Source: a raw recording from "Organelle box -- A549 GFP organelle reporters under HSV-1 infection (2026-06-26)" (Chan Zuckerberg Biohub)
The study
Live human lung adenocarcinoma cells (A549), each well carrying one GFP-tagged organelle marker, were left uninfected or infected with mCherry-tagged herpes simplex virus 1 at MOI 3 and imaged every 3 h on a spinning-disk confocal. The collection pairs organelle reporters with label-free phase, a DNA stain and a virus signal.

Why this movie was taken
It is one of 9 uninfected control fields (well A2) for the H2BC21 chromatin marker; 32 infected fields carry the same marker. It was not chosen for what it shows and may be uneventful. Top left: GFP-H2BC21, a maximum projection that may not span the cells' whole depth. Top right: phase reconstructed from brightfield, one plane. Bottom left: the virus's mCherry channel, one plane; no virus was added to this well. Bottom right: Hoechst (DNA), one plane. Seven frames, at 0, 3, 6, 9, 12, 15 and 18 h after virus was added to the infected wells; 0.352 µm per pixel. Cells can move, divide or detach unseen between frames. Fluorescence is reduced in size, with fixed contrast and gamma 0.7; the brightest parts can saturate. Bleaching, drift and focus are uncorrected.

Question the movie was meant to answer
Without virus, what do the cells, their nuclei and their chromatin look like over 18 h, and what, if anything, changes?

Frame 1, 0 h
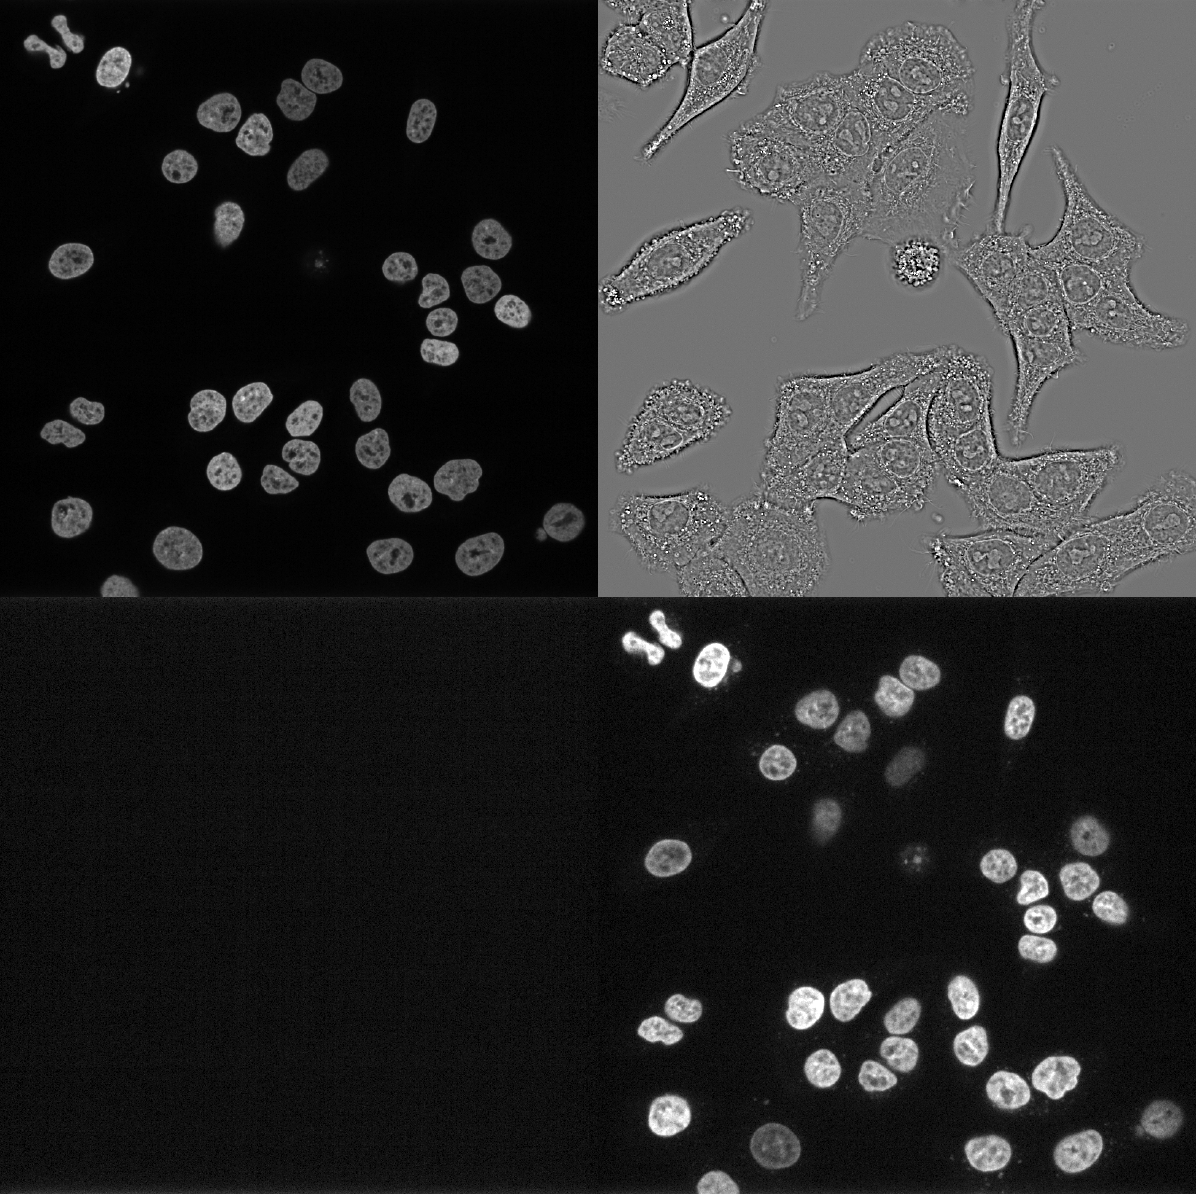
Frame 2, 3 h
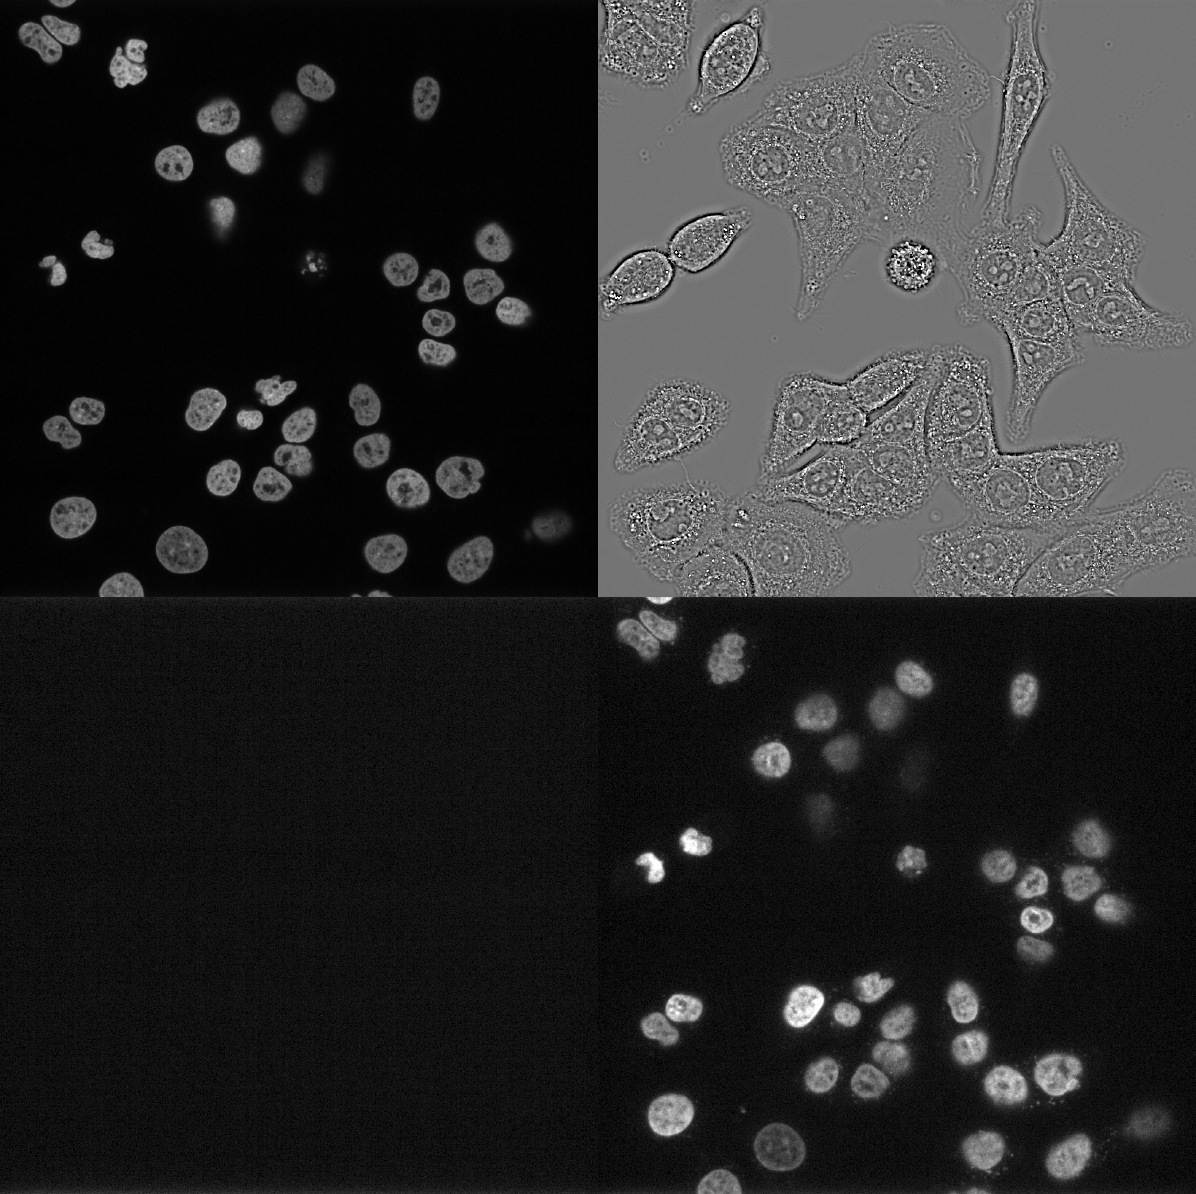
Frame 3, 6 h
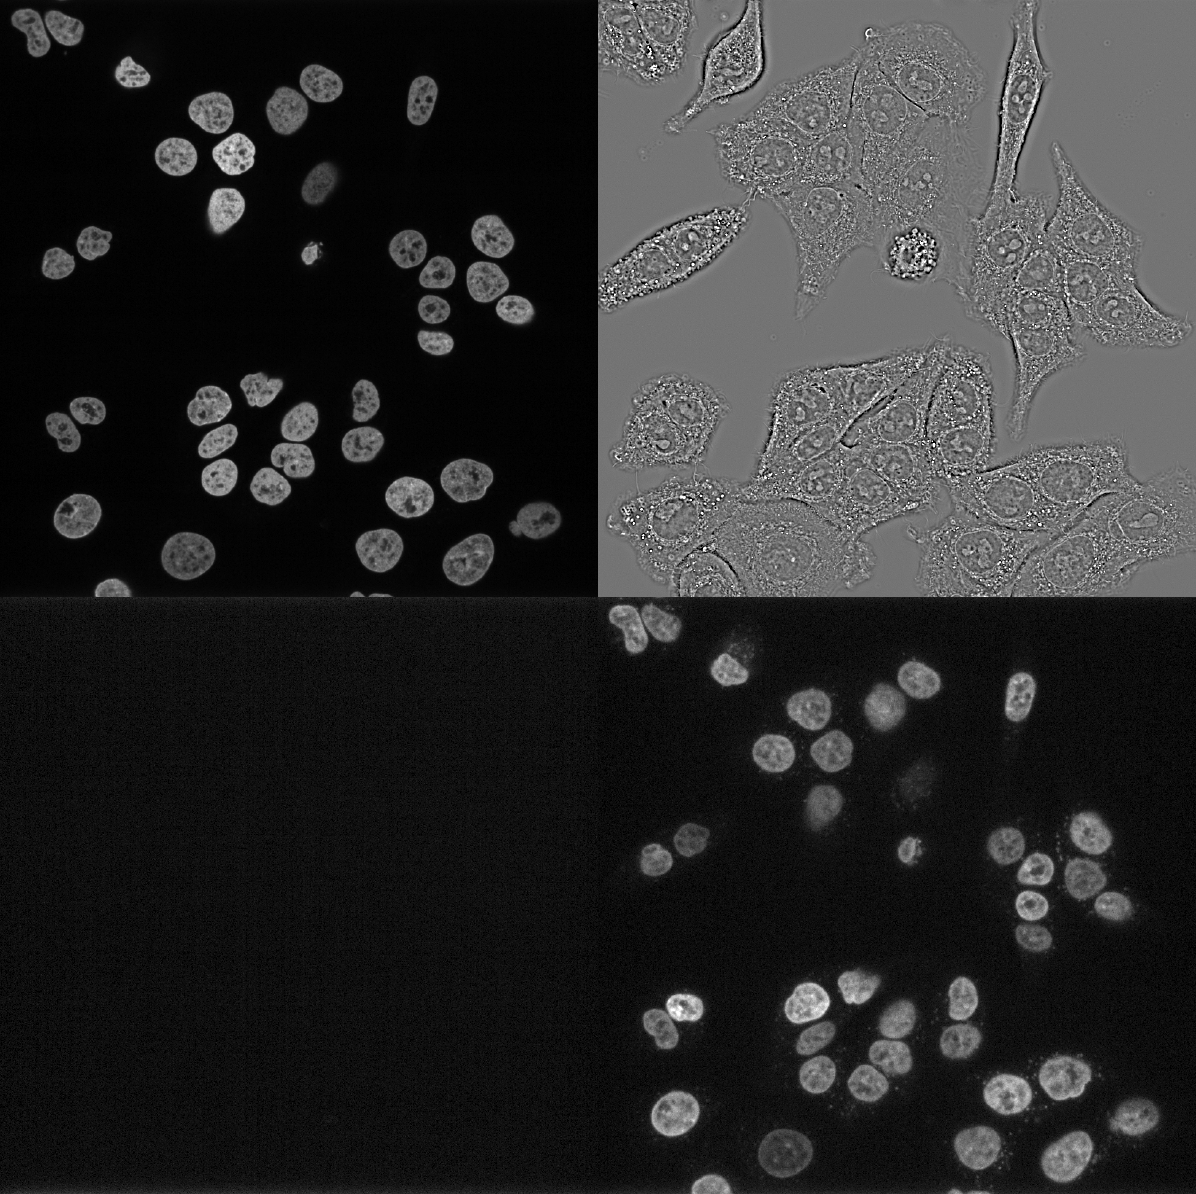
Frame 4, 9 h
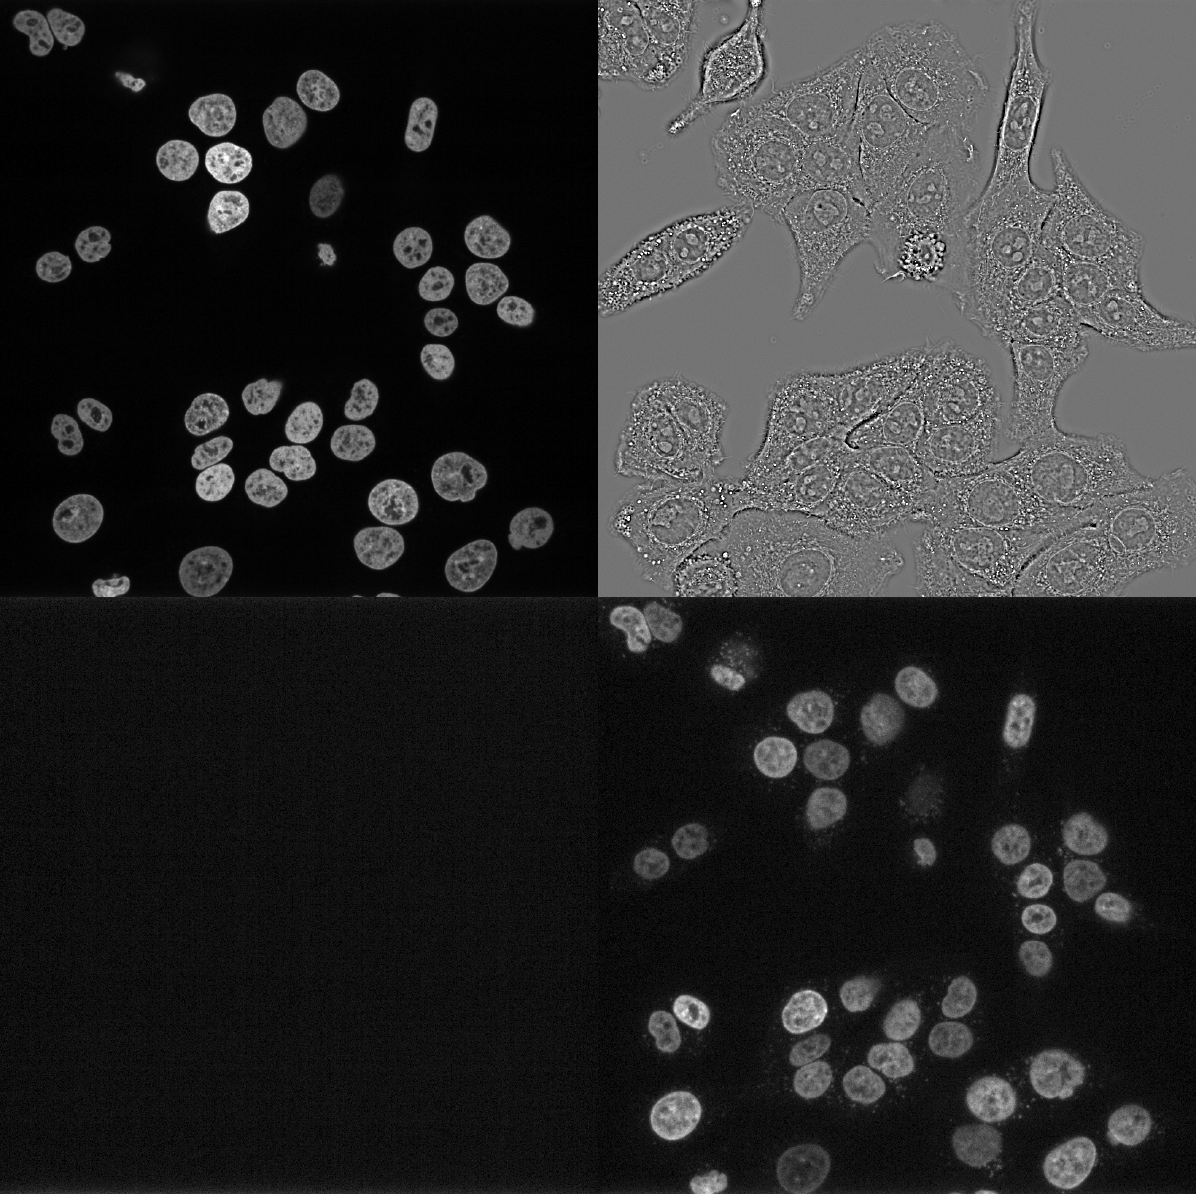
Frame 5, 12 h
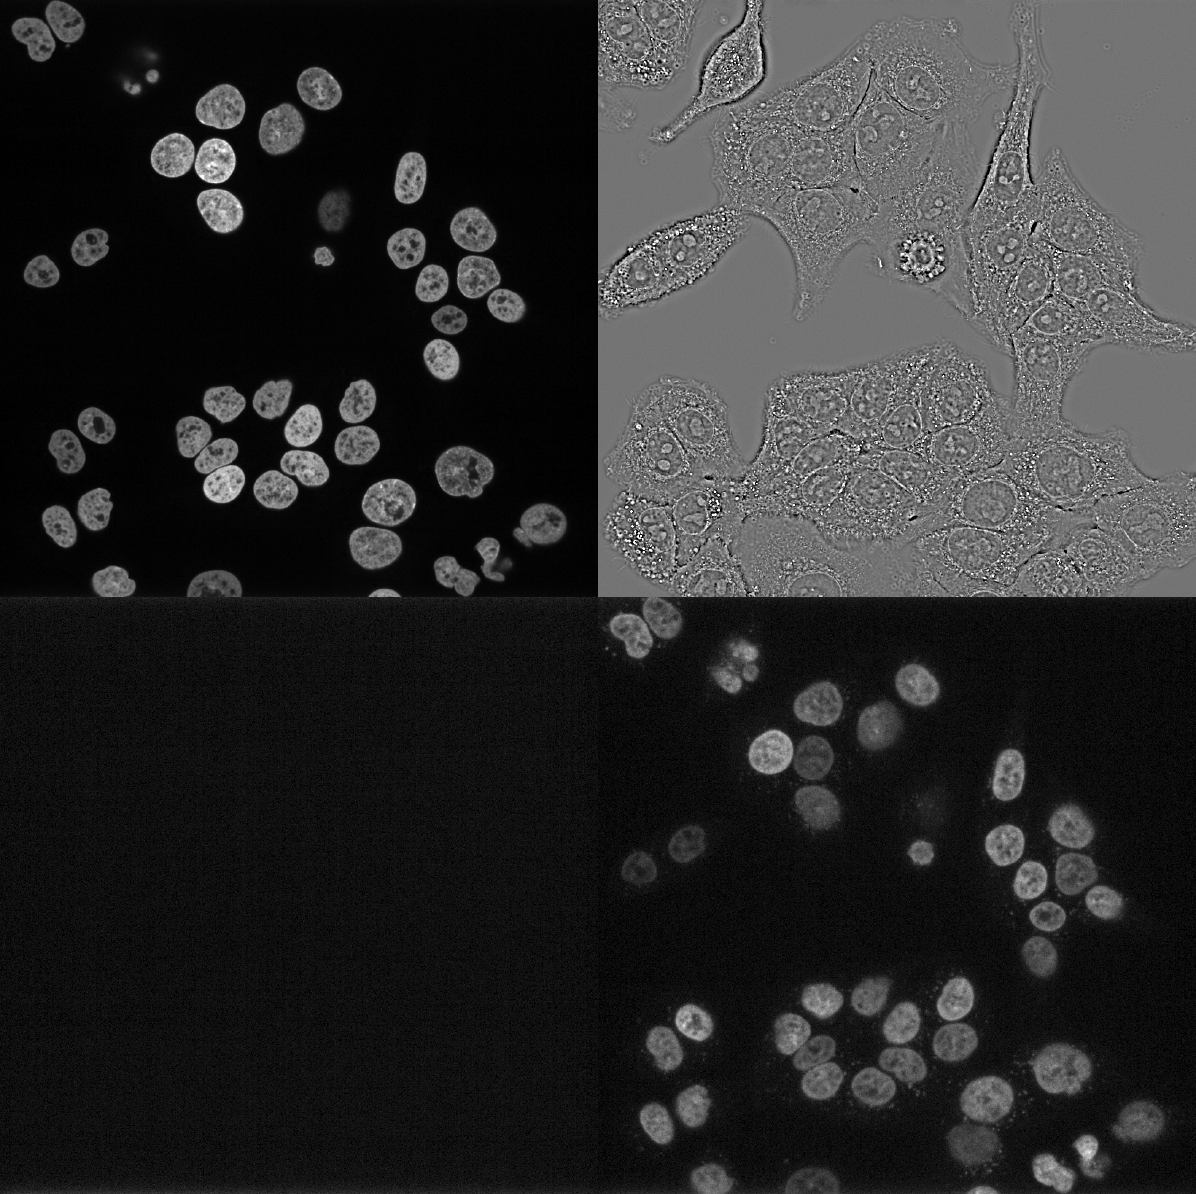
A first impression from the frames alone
Divisions pause early and then surge, as if cells were held before mitosis and released together. Seen: two divisions finish by 3 h, none is evident at 6 h, and one probable daughter appears at 9 h. Three divisions follow by 12 h, seven by 15 h, and at least two more plus a metaphase-like cell by 18 h. Nuclei that divide late first enlarge for many hours. Earlier notes report a similar late rise in three other fields of this well, which are not independent. Inference: a reversible S/G2 delay caused by Hoechst, light or handling fits enlarged nuclei followed by clustered divisions. Recovery from plating or chance phase clustering would also fit. It matters because the control clock may not be steady, so infected and control division rates would not be comparable at a single time.

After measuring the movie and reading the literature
Uninfected cells divide least at 3–6 hours
In four fields of one uninfected well, only 2 of 82 counted cell divisions finished between 3 and 6 hours of filming and 25 finished between 9 and 12 hours, but related cells divide in groups, so chance may explain this, and no available movie tests a cause.

No test of cause is possible here: there is no dye-free, low-light or second uninfected well among the movies, and no cell-cycle reporter. What can be tested is whether divisions paused and then surged.

The first reader's counts hold in the main field: 2, 0, 1, 3, 7 and 3 completed divisions per 3 h, one more at 15-18 h than was reported. That is 16 events, and a steady rate gives such unevenness about 9% of the time.

Counting three more fields of the same well gives 82 divisions: 9, 2, 16, 25, 16, 14. All four fields have 0 or 1 division at 3-6 h. Treated as independent events this looks strong (p=0.002), but neighbouring related cells divide together. With that allowed for, the low at 3-6 h has p=0.03-0.07, p=0.11 without the main field, and p=0.055 without edge events; the 9-12 h peak has p=0.11. So the low is suggestive and the surge is not shown beyond chance.

Several measurements go against cells being held and released together. None of the other three fields peaks when the main field does. Clearly condensed mitotic figures are absent at 3 h, but equally absent at 15 h, in the middle of the supposed surge. Two mitotic figures are present at 6 h. Cells that divided later had smaller nuclei at the start (164, 164, 148, 123 µm²), as ordinary progress through the cycle predicts. Nuclei do enlarge at 3-6 h, by 21% against 4-9% otherwise, but edges sharpen then too; sharpness-matched growth is 12% against 6-7%. Focus and a projection that may not span the cell can therefore produce part of the enlargement. They are less likely to produce the count, since newborn pairs stay visible for hours, though two missed events would weaken it. For a real brief dip: the low in four of four fields, and the build-up of large nuclei to 35% by 9 h followed by a fall to 20% at 15 h.

My reading: chance and clonal phase clustering about 50%; a brief, partial drop in mitotic entry of unknown trigger about 35%; earlier plating synchrony about 10%; missed divisions about 5%.

If the dip is real, its kind is known: SiR-Hoechst reduces mitotic entry (PMC5962532), near-UV delays mitosis (PMC12738901), and Hoechst 33342 slows proliferation (PMC11468280). The record has no paper and no dye or light dose. The practical lesson is modest: with this few cells, compare control and infected division by cumulative counts over several wells, not at one time.

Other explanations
1. A brief partial drop in mitotic entry after filming began, then recovery (about 35%), trigger unknown: Hoechst, near-UV light, medium change, cooling or plating. For: 2 of 82 divisions at 3-6 h in 4 of 4 fields; large nuclei rise from 14% to 35% by 9 h and fall to 20% by 15 h; the excess at 9-12 h is about as large as the shortfall at 3-6 h. Against: two main-field cells in interphase at 0 h divided by 3 h; two clear mitotic figures and a telophase pair are present at 6 h and one A_2_7 cell divided at 3-6 h; cells that divided later had smaller nuclei at 0 h (medians 164, 164, 148, 123 µm² for 6-9, 9-12, 12-15, 15-18 h), which is ordinary progress, not one held G2 pool; later exposures every 3 h did not stop division.
2. Partial synchrony from plating before filming (about 10%). For: nuclei grow together at 3-6 h. Against: mitoses and fresh pairs are present at 0 h; no plating record.
3. Missed divisions from focus or the projection (about 5% for the count). Two missed events would be enough to weaken the low to p=0.07. Object number rises only from 174 to 188 at 3-6 h, and newborn pairs normally stay visible.
Within rival 1, Hoechst or light damage is only one candidate: Hoechst signal falls steeply from 0 to 3 h, from bleaching, efflux or focus, which does not show damage.

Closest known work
Nearest opened: PMC5962532. SiR-Hoechst lowers mitotic entry in RPE1 and U2OS over 18-19 h of imaging, modelled as S/G2 delay. Same: a live DNA dye and fewer cells entering mitosis. Differs: other dye and cells, dose controls, delays of 8 h or more. What would be left as new is only a possible short dip with recovery in these A549 control fields.
PMC12738901, PhotoFiTT (opened): near-UV from 0.6 J/cm² delays mitosis in CHO, with HeLa also tested; controlled doses.
PMC11468280 (opened): Hoechst 33342 at 57 nM and above slows proliferation; it cites G2/M arrest at 5 µM in glioma cells; low dose and light were harmless in ARPE-19. No early dip and surge.
Abstracts only, not opened: PMC5007458 (reversible early-G2 arrest; antephase), PMC10620154 (light prolongs mitosis), PMC10509460 (SiR-DNA segregation errors), PMC8718804 (blue light in PC3).

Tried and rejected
Field overlap as false replication: mask cross-correlation at frame 1 found no convincing shared nuclei (best Dice 0.58 or less). Raw tracker candidates were not used as counts, because it splits lobed nuclei and links wrong neighbours; crops and sheets were judged by eye, by one unblinded observer, with 1-2 events of uncertainty per cell of the table. An automatic detector of small bright objects (8, 11, 7, 12, 8, 14, 21) was rejected as a count: most hits were edge pieces or newborn nuclei; it served as a crop check. Integrated Hoechst as DNA content: rejected, single plane and steep signal loss. Integrated GFP jumps with focus (1.22 at 3-6 h), so it does not prove S phase. No clear mitotic figures at 0 h in two infected fields: noted, not pursued. The upper-left bright cell in the main field (fragments at 9-12 h, lobed nuclei at 15 h) was ambiguous and not counted.

